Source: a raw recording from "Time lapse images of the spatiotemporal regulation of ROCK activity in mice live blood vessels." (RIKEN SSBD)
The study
Subcutaneous arterioles of living mice were imaged by two-photon microscopy before and after focal laser ablation. Mice expressed FRET biosensors for ROCK, ERK or PKA, or a calcium sensor in smooth muscle; some were given fasudil, hexamethonium, atropine or PBS.

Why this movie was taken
It is one of several control-group recordings with the ROCK sensor, for comparison with drug-treated mice. Top: total sensor fluorescence (grey; structure, not activity). Bottom: FRET/CFP ratio relative to its own baseline, blue 0.8 through green 1.05 to red 1.3 (higher = more ROCK activity), dimmed where signal is weak, grey where a detector saturated. One optical plane, 134 x 67 µm, 0.262 µm/pixel; 65 frames, 2.76 s apart, 0 to 175 s. Frames 1-20 are baseline; 21-25 are black (no images), and ablation is inferred to fall in this pause; imaging resumes at frame 26 (68 s). The saved target, presumably the ablation site, is 52% across and 41% down the field. The sensor is not specific to smooth muscle. Ratios are uncalibrated, can drift, and are unreliable in burned tissue and flowing blood. Focus and motion are uncorrected; channel identities are inferred.

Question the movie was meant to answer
Do the arteriole's shape and ROCK sensor ratio change after focal laser ablation, and if so where and when?

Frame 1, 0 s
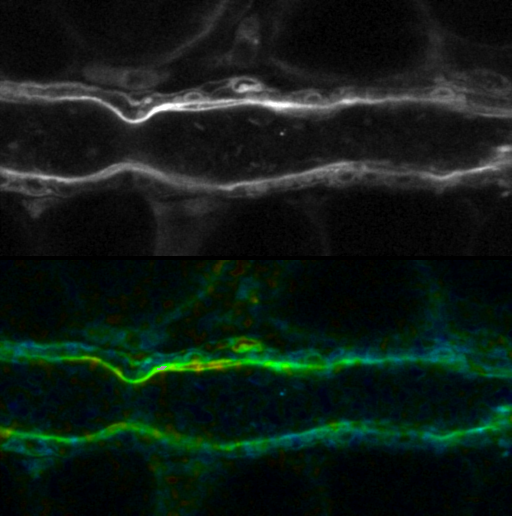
This is a living subcutaneous arteriole cut lengthwise: a blood-filled lumen, dark because plasma and blood cells carry little sensor, lies between two walls. The bright, thin inner line is probably endothelium, perhaps with elastic lamina. Outside it, small rings with dark centres are probably smooth muscle cells, which wrap around the vessel and so appear in cross-section, their nuclei low in sensor. The large dark spaces beyond are probably fat cells, with thin strands of stroma or capillary between them.

In arterioles generally, calcium activates myosin light-chain kinase to shorten smooth muscle, while ROCK inhibits myosin phosphatase and so sustains the contraction. Small changes in radius strongly alter flow. Ablation, apparently aimed at the upper wall near mid-vessel, will test whether local injury raises ROCK activity and narrows the vessel, and how far either response spreads.

For now the wall is intact and the vessel open, roughly 18-20 µm wide along most of its length. It already narrows to about 11 µm upstream or downstream of the target (flow direction is unknown), where both walls bulge inward, probably from local tone. The ratio sits near baseline, somewhat higher along the inner lining than in the outer layer; as the sensor is uncalibrated and not muscle-specific, that difference need not mean higher ROCK activity.

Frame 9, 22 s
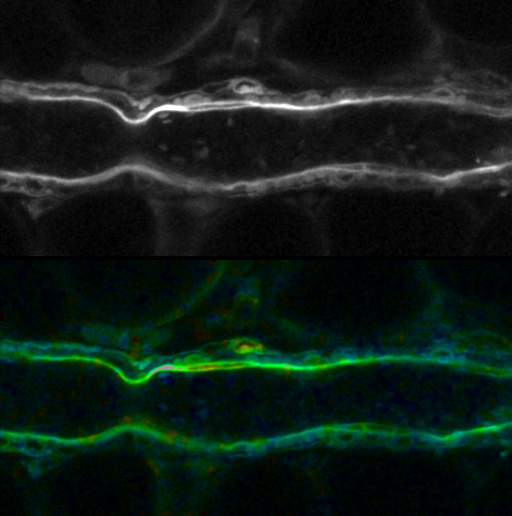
The arteriole holds steady tone through this baseline: the open stretches and the narrow neck keep their width and contour, and the wall ratio only flickers. The smooth muscle is thus neither shortening nor relaxing measurably, and there is no sustained change in the ROCK signal. The inner lining beside the neck partly saturates a detector, so its ratio can't be trusted there.

The blood is unexpectedly slow. In flowing arterioles cells would usually cross this field between frames, yet here a speck barely shifts from 0 to 3 s. What looks like the same larger body stays just beyond the neck from 11 to 22 s, drifting a few micrometres and then back. Small flecks also linger beside the neck. The flecks are probably platelets and the larger body a leukocyte or small platelet clump. Flow is probably weak or nearly stalled before injury, perhaps from resistance outside the field or pressure on the tissue. Later stasis therefore could not be attributed to ablation alone.

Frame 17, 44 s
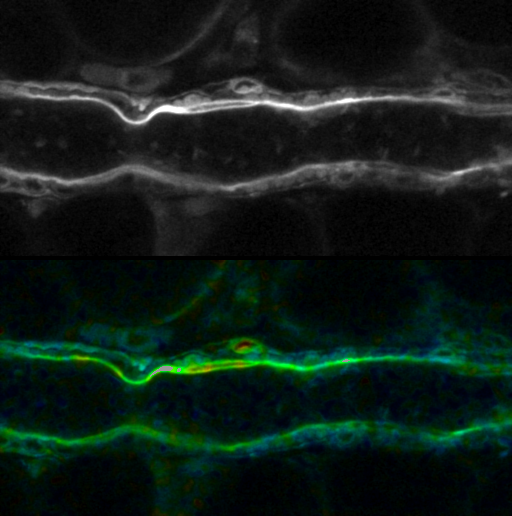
The arteriole still holds its resting tone: the neck stays near 11 µm, the open stretches keep their width, and the wall's ROCK sensor ratio only flickers. One small ring-shaped cell in the outer wall, beside the target, has kept a higher ratio than its neighbours throughout the baseline, so that difference predates injury.

A little beyond the target, on the side away from the neck, soft wall material swells about 2-3 µm into the lumen, most strongly at 38 s, then partly recedes. A fainter version came and went during the first 8 s. Because it recurs, the bright lining beside it barely moves and no sustained ratio rise accompanies it, this is probably the curved wall entering the optical plane as the tissue shifts, although a weak local contraction can't be excluded.

The blood is slow but not stopped. The larger body has probably moved almost 20 µm farther from the neck by 25 s. Where a fleck pattern can be followed from one frame to the next, it mostly shifts about 1-9 µm, or at most some 3 µm/s. The net drift is away from the neck, with brief reversals, so the neck side is probably upstream.

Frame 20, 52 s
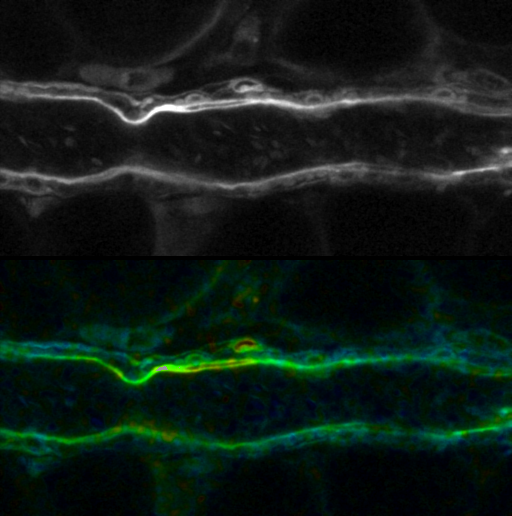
The arteriole reaches the end of its baseline with tone unchanged. Neither wall moves lastingly inward or outward, and the neck and open stretches keep their widths, so this is the resting state against which the injured vessel will be judged. The ROCK ratio also shows no sustained rise; the outer-wall cell beside the target remains higher than its neighbours, and small patches near the neck are within earlier flicker.

Two muscle-like cells in the upper wall, one on each side of the target, show dark nuclei at 46 and 52 s but look filled at 44 and 49 s. Such back-and-forth change suggests tissue moving through the optical plane, probably with breathing or pulse, and supports reading the earlier soft bulge as plane shift rather than contraction.

In the lumen, flecks about 2 µm long, probably platelets, keep drifting away from the neck by about 1-7 µm per frame, far slower than in a freely flowing arteriole. More lie mid-lumen at 49 and 52 s, but they form no visible wall-bound clump, so there is no sign of a thrombus before injury.

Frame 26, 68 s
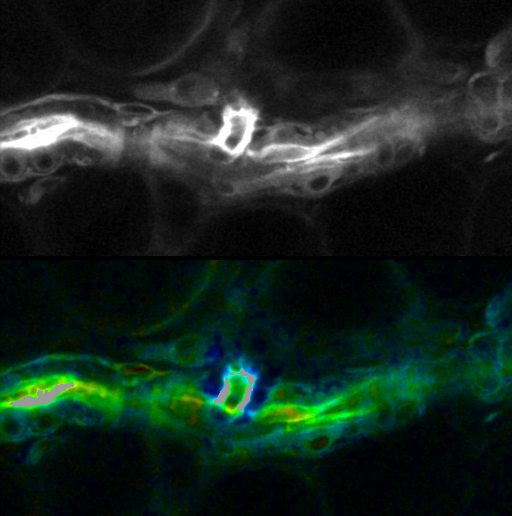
The arteriole has apparently constricted along most of the field during the roughly 16 s pause, so its onset and speed are unrecorded. The dark open lumen is gone, and the inner linings are packed into bright lengthwise strands, probably folds. Below them, smooth muscle cells look rounder and thicker, as muscle does when it shortens around a vessel. Injury probably triggered calcium-driven contraction spreading well beyond the burn. Loss of pressure could also collapse the vessel, and a plane now grazing the wall could exaggerate closure, especially where the vessel curves away at the far end.

The bright, hollow ring, about 8-10 µm across, is probably burned wall. It lies about 8 µm from the saved target, on the neck side, while what looks like the same outer cell near the former neck has moved about 14 µm the other way. The two have converged, which suggests local puckering. The ring's ratio is not ROCK activity.

The ROCK ratio rises only in patches: near the burn, and more faintly in a flattened cell at the outer edge of the upper wall on the neck side. Outer muscle mostly stays near or below baseline. Rapid narrowing therefore has no matching, wall-wide ROCK rise yet.

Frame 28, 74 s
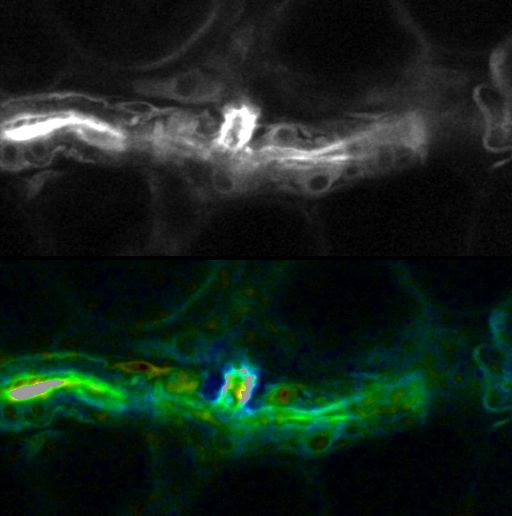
The arteriole stays closed over these 6 s, with no dark lumen reopening, so the narrowing is holding so far. How much of it is contraction is harder to judge. Between the former neck and the burn, bands running across the vessel are clearest at 71 s and then fade. They are probably smooth muscle cells seen from their outer face as they wrap around, which means the plane grazes the wall there and cannot show the lumen.

On the neck side, the folded lining packs into a slimmer strand and the outer edge of the wall below becomes wavy. Further shortening could buckle it this way, but the neighbouring muscle cells also shift a few micrometres and blur, so plane shift contributes. The burned ring's hollow narrows, probably as damaged wall draws together.

The raised ratio patches in the lining beside the burn at 68 s largely fade by 71 s, so they were not a sustained ROCK response. The flattened cell on the neck side behaves differently: faintly raised at 68 and 71 s, its high-ratio area roughly triples by 74 s. A muscle-like cell just beyond the burn begins to rise as well.

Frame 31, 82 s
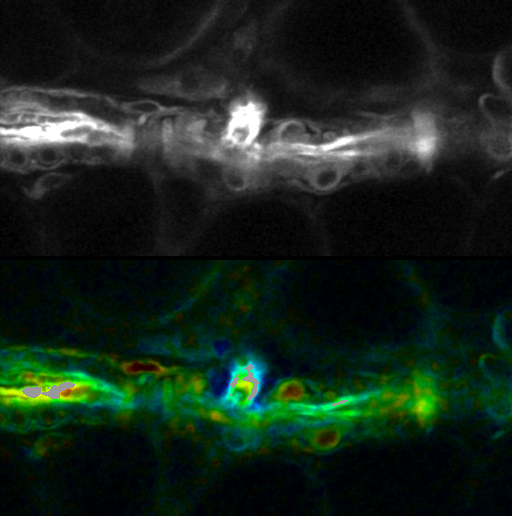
The arteriole remains closed, with folded lining and no reopened lumen. On the neck side, the lining that looked like one slim strand spreads back into several folds by 82 s, while the wavy outer edge below gives way to rounded muscle cells with clear nuclei. That quick reversal weakens my suggestion that further shortening buckled the wall at 74 s; the plane probably moved, as the vessel's middle also slid about 2 µm away from the neck.

The ROCK sensor now shows a lasting local signal. The flattened cell on the neck side peaks in extent at 79 s and stays high at 82 s. It lies at the wall's outer edge, so it may be a perivascular cell rather than muscle. Muscle-like cells beyond the burn, in both walls, are also high at their centres by 82 s. Local ROCK activation is possible, but these centres are dim and the plane is moving.

A weaker change spreads through the wall. The rounded muscle below the neck-side lining and the outer layer beyond the burn creep to about 5-8% above their own pre-injury ratios by 82 s, while the fat rims outside have not changed. If real, this rise follows closure instead of preceding it.

The burned ring's hollow keeps filling, probably as damaged wall draws together.

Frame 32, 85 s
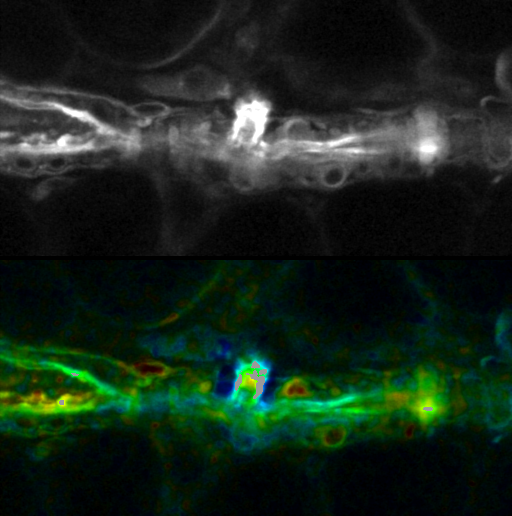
The arteriole partly reopens on the neck side within one 2.8 s frame, probably because blood pressure has pushed back into a collapsed lumen. The folded lining there parts into two walls up to about 10 µm apart, and the upper one straightens while the wall outside it looks thinner, as stretch would make it. Neighbouring muscle below keeps recognisable nuclei and moves only about 2 µm, so a plane shift may contribute but is less likely to be the whole cause. Muscle relaxation alone would usually be slower.

This weakens my reading of the neck-side closure as held contraction: loss of pressure probably mattered too. The opening tapers shut before the burn, and the lining beyond it stays packed, so reopening is local. Bright lumps on the lower lining could be remaining folds, endothelial cells or blood cells; their high ratio is unreliable.

The ROCK sensor stays high in the flattened upper-wall cell and the upper cell beyond the burn, but weakens in the lower one. Outer muscle edges up further, to about 7-11% above its pre-injury ratio, so the segment opens while its sensor signal is rising. A fall in ROCK activity is therefore unlikely to have opened it.

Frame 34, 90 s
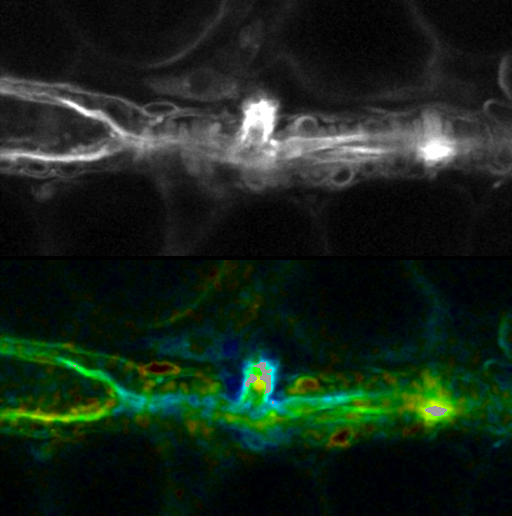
The arteriole's reopened segment keeps filling over these 5.5 s, with pressurised blood pushing back the wall, while the part next to the burn stays shut. On the neck side the two linings move apart from about 11 to 14 µm. The lower lining's lumps become a thin, smooth line with a few grains near the closed end. Most lumps were therefore probably folds pulled flat. The muscle cells below them also flatten, as circumferential stretch would make them, which strengthens the pressure explanation over plane shift.

The closed end turns from a slim taper into a blunt one and advances only a few micrometres, partly because all the tissue slides about 2 µm away from the neck. Muscle bands crossing the vessel there may be holding it shut, although the plane grazes the wall. Flecks near the end may be platelets, but no clot is visible.

The ROCK ratio stays high in the flattened upper-wall cell but fluctuates in both cells beyond the burn. The widening segment's outer muscle holds about 8-9% above its pre-injury ratio. A fat-cell rim outside the vessel has now risen by about 5% too, so part of that change may be field-wide drift rather than ROCK.

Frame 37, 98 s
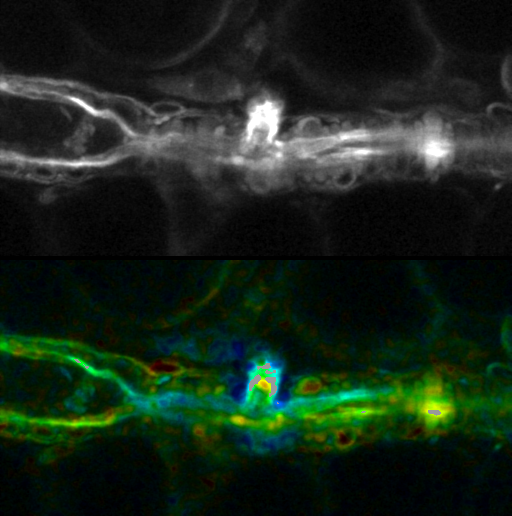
The arteriole's reopened neck-side segment now behaves like a blind-ended pocket, still distended but not yet forcing the vessel open at the burn. Its linings part slightly further, from about 14 to 16 µm. The closed end advances only about 2 µm beyond the tissue's own roughly 1 µm slide, so filling has slowed. The lining beyond the burn stays packed. Contracted muscle, burned tissue or adhering folds could each maintain the seal.

A granular body, about 7 by 10 µm, appears in the pocket at 93 s, is faint at 96 s and is sharp near the closed end at 98 s. If it is the same body, it drifts only a few micrometres, as expected where blood has no exit. It is probably a loose platelet cluster or a leukocyte; no firm wall attachment is visible.

The ROCK ratio stays high in the flattened upper-wall cell and now in both muscle-like cells beyond the burn, which supports a local response, though their centres are dim. Outer muscle on both flanks holds a smaller rise, about 9-12% above its pre-injury level. The lower wall directly beneath the burn goes the other way, from near baseline at 79 s to about 0.92, probably from injury or altered optics and not necessarily from lower ROCK activity.

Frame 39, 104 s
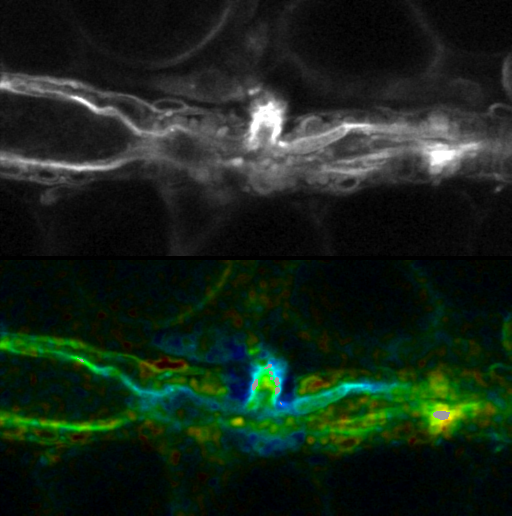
The arteriole is starting to reopen past the closure, probably because pressurised blood is leaking through the folded segment at the burn. By 101 s a dark space parts the lining just past the pocket's blunt end, and by 104 s the packed lining beyond the burn separates by about 6-7 µm, leaving the upper lining as one crisp strand. The lower muscle-like cell beyond the burn flattens between 101 and 104 s, as stretch would make it, although a plane shift could also sharpen this gap. No continuous channel is visible past the burn, so restored flow isn't established.

The burned ring has by now slid about 8 µm away from the neck since 68 s, back to the saved target and about twice as far as the deeper stroma. The puckered wall is therefore probably lengthening again as it refills.

The pocket is about 16 µm wide. Its granular body moves about 4 µm toward the closed end at 101 s and is gone at 104 s, so it was probably loose; it may have passed through or left the plane.

The ROCK ratio stays high in the flattened upper-wall cell, but weakens at 104 s in both cells beyond the burn. Outer muscle keeps its modest rise without a further step as the lumen opens.

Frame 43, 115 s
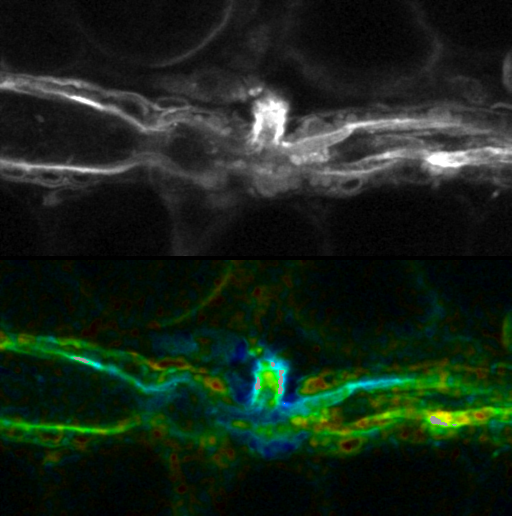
The arteriole keeps reopening on both sides of the burn, while platelets probably begin to gather at the injury itself. Beyond the burn, the lining parts over a longer stretch toward the far end, reaching about 8-9 µm by 115 s with loose folds still lying in the gap. On the neck side, the linings no longer meet at the pocket's blunt end: they stand about 7 µm apart with haze between, leading to the dark space noted earlier. Returning pressure remains the likeliest cause, although the brief blurring at 109 s shows the plane still moves.

Grains appear beside the lining nearest the burn at 109 s, increase at 112 s and form a clump about 10 by 6 µm by 115 s. A young thrombus fits best, but packed blood cells could look similar. It may help plug the still-unresolved segment.

The ROCK ratio stays high in the flattened upper-wall cell, over a smaller area than at 104 s, and recovers in both cells beyond the burn. Outer muscle on both flanks keeps its smaller rise. The upper lining beyond the burn has dropped to about 0.95-0.96, below its pre-injury level near 1.0, while the lining opposite stands near 1.09. Linings in one vessel can thus diverge after injury, although one has been burned and the other has not.

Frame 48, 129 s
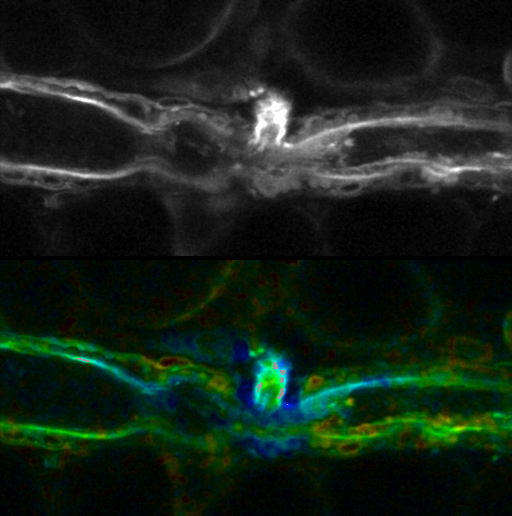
The arteriole keeps refilling on both sides of the burn, where returning pressure is probably pulling the folded lining flat. Loose folds still fill much of the far gap at 123 s, but by 126-129 s they clear, the upper lining loses its kink to form one smooth arc, and the lumen opens to about 10 µm. Farther out, the bright lump on the lower lining shrinks into a thinner strand, so it was probably bunched lining. The neck-side lumen also widens slowly, from about 17-18 to 19 µm, and its flecks shift only a few micrometres between most frames. No continuous channel crosses the burn.

The clump beside the burn is not growing steadily: its grains thin out while a round body about 3 µm across, with a raised ratio near 1.2, stands out at its edge from 118 s, shifts a few micrometres, then dims by 129 s. It could be a swollen platelet or cell fragment. This weakens my stable-thrombus reading, though plane shift may contribute.

The ROCK ratio stays raised in the flattened upper-wall cell and in both cells beyond the burn, and outer muscle holds its modest rise without changing further. The upper lining keeps falling, to about 0.93 beyond the burn and 0.96-0.98 on the neck side, so reopening does not move the sensor in one direction along the wall.

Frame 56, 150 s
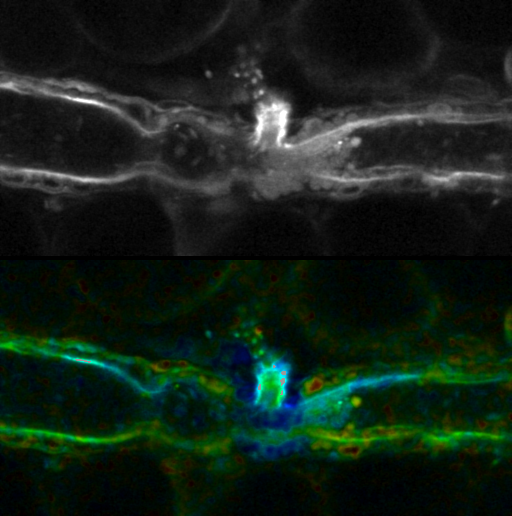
The arteriole is probably sealing its injury from within while returning pressure pushes blood out through the burn. Just beyond the burn, grainy material fills in until, by 150 s, an even wedge spans most of the gap between the linings. Its granular texture and blunt edge toward the lumen fit a platelet plug, reviving the thrombus reading I weakened at 129 s. The round body at its edge vanishes at 142 s and returns, so it probably left the plane.

One or two bright specks had marked the ring's outer edge for some 40 s. Between 142 and 148 s many more, 1-2 µm across, appear outside the vessel, up to about 12 µm beyond the ring, and persist. Platelets leaking through perforated wall fit best, though burn debris is possible, or a plane shift that brought them into view.

Beyond the plug, the lumen widens from about 11 to 14 µm as its lower fold flattens, and the neck-side lumen reaches its pre-injury width of about 19-20 µm. Flecks gather in the rounded space on the burn's neck side, but no clear channel crosses it.

The ROCK ratio stays high in both cells beyond the burn, while the flattened cell's high-ratio area has shrunk to roughly a third of its size at 104 s. Outer muscle holds its modest rise as the vessel widens. The upper lining falls further, to about 0.92 beyond the burn and 0.95 on the neck side.

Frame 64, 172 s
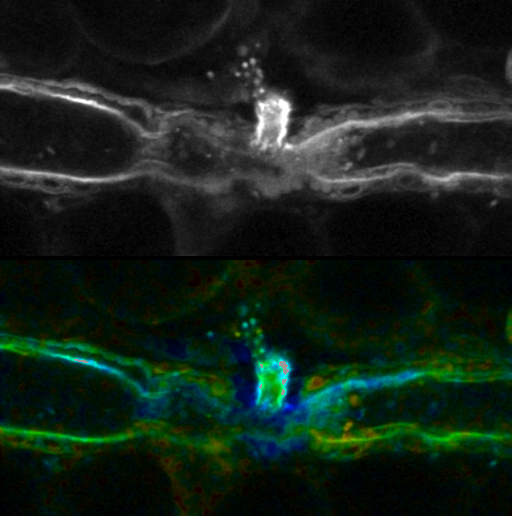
The arteriole seems to have reached a temporary balance: both flanks stay distended while the injured stretch remains blocked. The neck-side lumen holds near 20 µm, close to its pre-injury open width, and the lumen beyond the plug holds near 13-14 µm. The plug persists across the gap but its edge no longer advances, as expected if platelet recruitment has slowed. Its round edge body vanishes at 153 s, returns at 161 and 170 s, then disappears again, so plane motion is still important.

On the neck side, the rounded space fills with haze and faint strands by 172 s, leaving a sharp, blunt end to the pocket. This could be more platelet material or wall folds grazed by the plane. A thin dark slit under the burn may be residual lumen, but it doesn't connect the two sides.

The specks outside persist without spreading much farther, consistent with slowed leakage or static debris. The upper and lower cells beyond the burn keep a raised ROCK ratio. The flattened cell's high-ratio area, fluctuating, continues the decline begun after about 104 s and is now roughly a sixth of its size then, so its response is probably subsiding, unless the cell is leaving the plane. Outer muscle stays modestly raised and the upper lining stays low.

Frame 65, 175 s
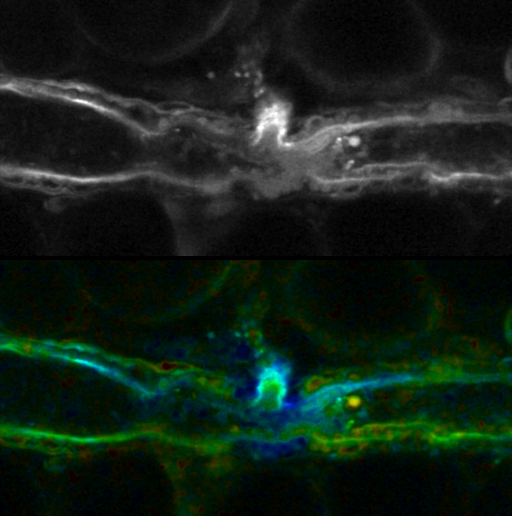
The arteriole ends the recording still blocked at the injury and distended on both sides. The neck-side lumen stays near 19-20 µm and the far-side lumen near 13-14 µm. Most differences over these 2.8 s come from the plane shifting: the burned ring becomes an arch, several outside specks dim, the plug's round edge body returns, and the upper muscle-like cell beyond the burn now shows a dark nucleus. The top of the plug also resolves into strands continuous with the lining, so part of what I called platelet plug may be folded or grazed wall.

The flattened cell regains a small high-ratio patch, but over only about a quarter of the area it had at 104 s, so its signal has declined without vanishing.

Overall, the vessel appeared closed when imaging resumed after injury and reopened on both flanks from 85 s, probably as pressure returned, but not visibly through the burn. The strongest ROCK sensor rises stayed in a few cells near the injury. A weaker rise, up to about 10%, appeared in the outer muscle on both flanks after closure and persisted through reopening, but fat rims outside the vessel later rose similarly, so it may not be muscle ROCK. One plane cannot exclude a channel elsewhere or separate contraction from collapse.

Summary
Arteriolar smooth muscle sets lumen width by shortening around the vessel; calcium starts contraction and ROCK helps sustain it by inhibiting myosin phosphatase (PMC12650322), while blood pressure holds the wall open. From 0 to 52 s the arteriole kept steady tone, about 18-20 µm wide with an 10-11 µm neck, and its sensor ratio only flickered. Blood was already unusually slow, mostly drifting away from the neck at a few µm/s or less. When imaging resumed at 68 s, the wall was burned, the lumen appeared closed, the lining was folded and the muscle cells were rounded. Contraction, collapse and plane shift probably all contributed. At 85 s the neck side began reopening abruptly, probably under returning pressure, and by about 134 s it had regained its original width. The far side followed from about 101 s. The burned wall, first displaced about 8 µm toward the neck, slid back as the vessel refilled. From 109 s grainy material gathered near the burn, becoming a wedge by 150 s, probably platelets mixed with folded wall; many specks appeared outside at 145-148 s, suggesting leakage. At 175 s both flanks were open, about 20 and 13-14 µm wide, with no visible channel through the injury.

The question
Partly answered. Shape clearly changed: the lumen was open at 0-52 s, closed at 68 s along most of the field, and reopened on the flanks from 85 s, while the injured stretch stayed blocked to 175 s. The ratio changed most in single cells: a flattened, perhaps perivascular, cell on the neck side was faintly raised at 68 s, peaked in extent at about 79 s and shrank after 104 s, and two muscle-like cells beyond the burn were high from about 82 s. Outer muscle on both flanks also rose, by about 5-8% at 82 s and up to 10% or so from 90 s, after closure and without falling as the lumen reopened. Fat rims outside the vessel later rose by a similar amount, so some of this may be drift. The upper lining and the wall beneath the burn fell below baseline. Onset is lost in the pause; one moving plane, dim cells and burn artefacts limit attribution to ROCK. One fasudil recording from the same dataset also closed and reopened, and its wall and perivascular ratios rose by about 15-20%, so a raised ratio cannot be assigned to ROCK alone, unless its dose was too low.

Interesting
1. The lining on the injured side fell from 1.0 before injury to about 0.92 beyond the burn by 139 s, and from 1.04 to 0.95 on the neck side by 142 s, while the opposite lining stayed above baseline. Another control recording shows a similar one-sided fall. Here it deepened over a minute, which argues against bleaching by the ablation pulse alone. Endothelial ROCK activity may have dropped, but dying cells or optical effects are plausible. Confidence is moderate for the fall, low for the cause; a phosphorylation-dead sensor and endothelium-specific expression would test it.

2. The muscle-layer rise followed closure and outlasted reopening, so it does not simply track diameter here. ROCK might support recovery of tone once pressure returns. Confidence is low; a motion-corrected, muscle-specific sensor with pressure and calcium recording would help.

3. A round body at the plug's edge has a ratio of about 1.1-1.2 whenever clearly in view from 118 to 175 s, whereas the plug settles near 0.95. A low-ratio grainy plug beside the burn also forms in another control. The body might be a ballooned, procoagulant platelet or a detached cell fragment. Confidence is low; labelled platelets, annexin V and volumetric imaging could identify it.

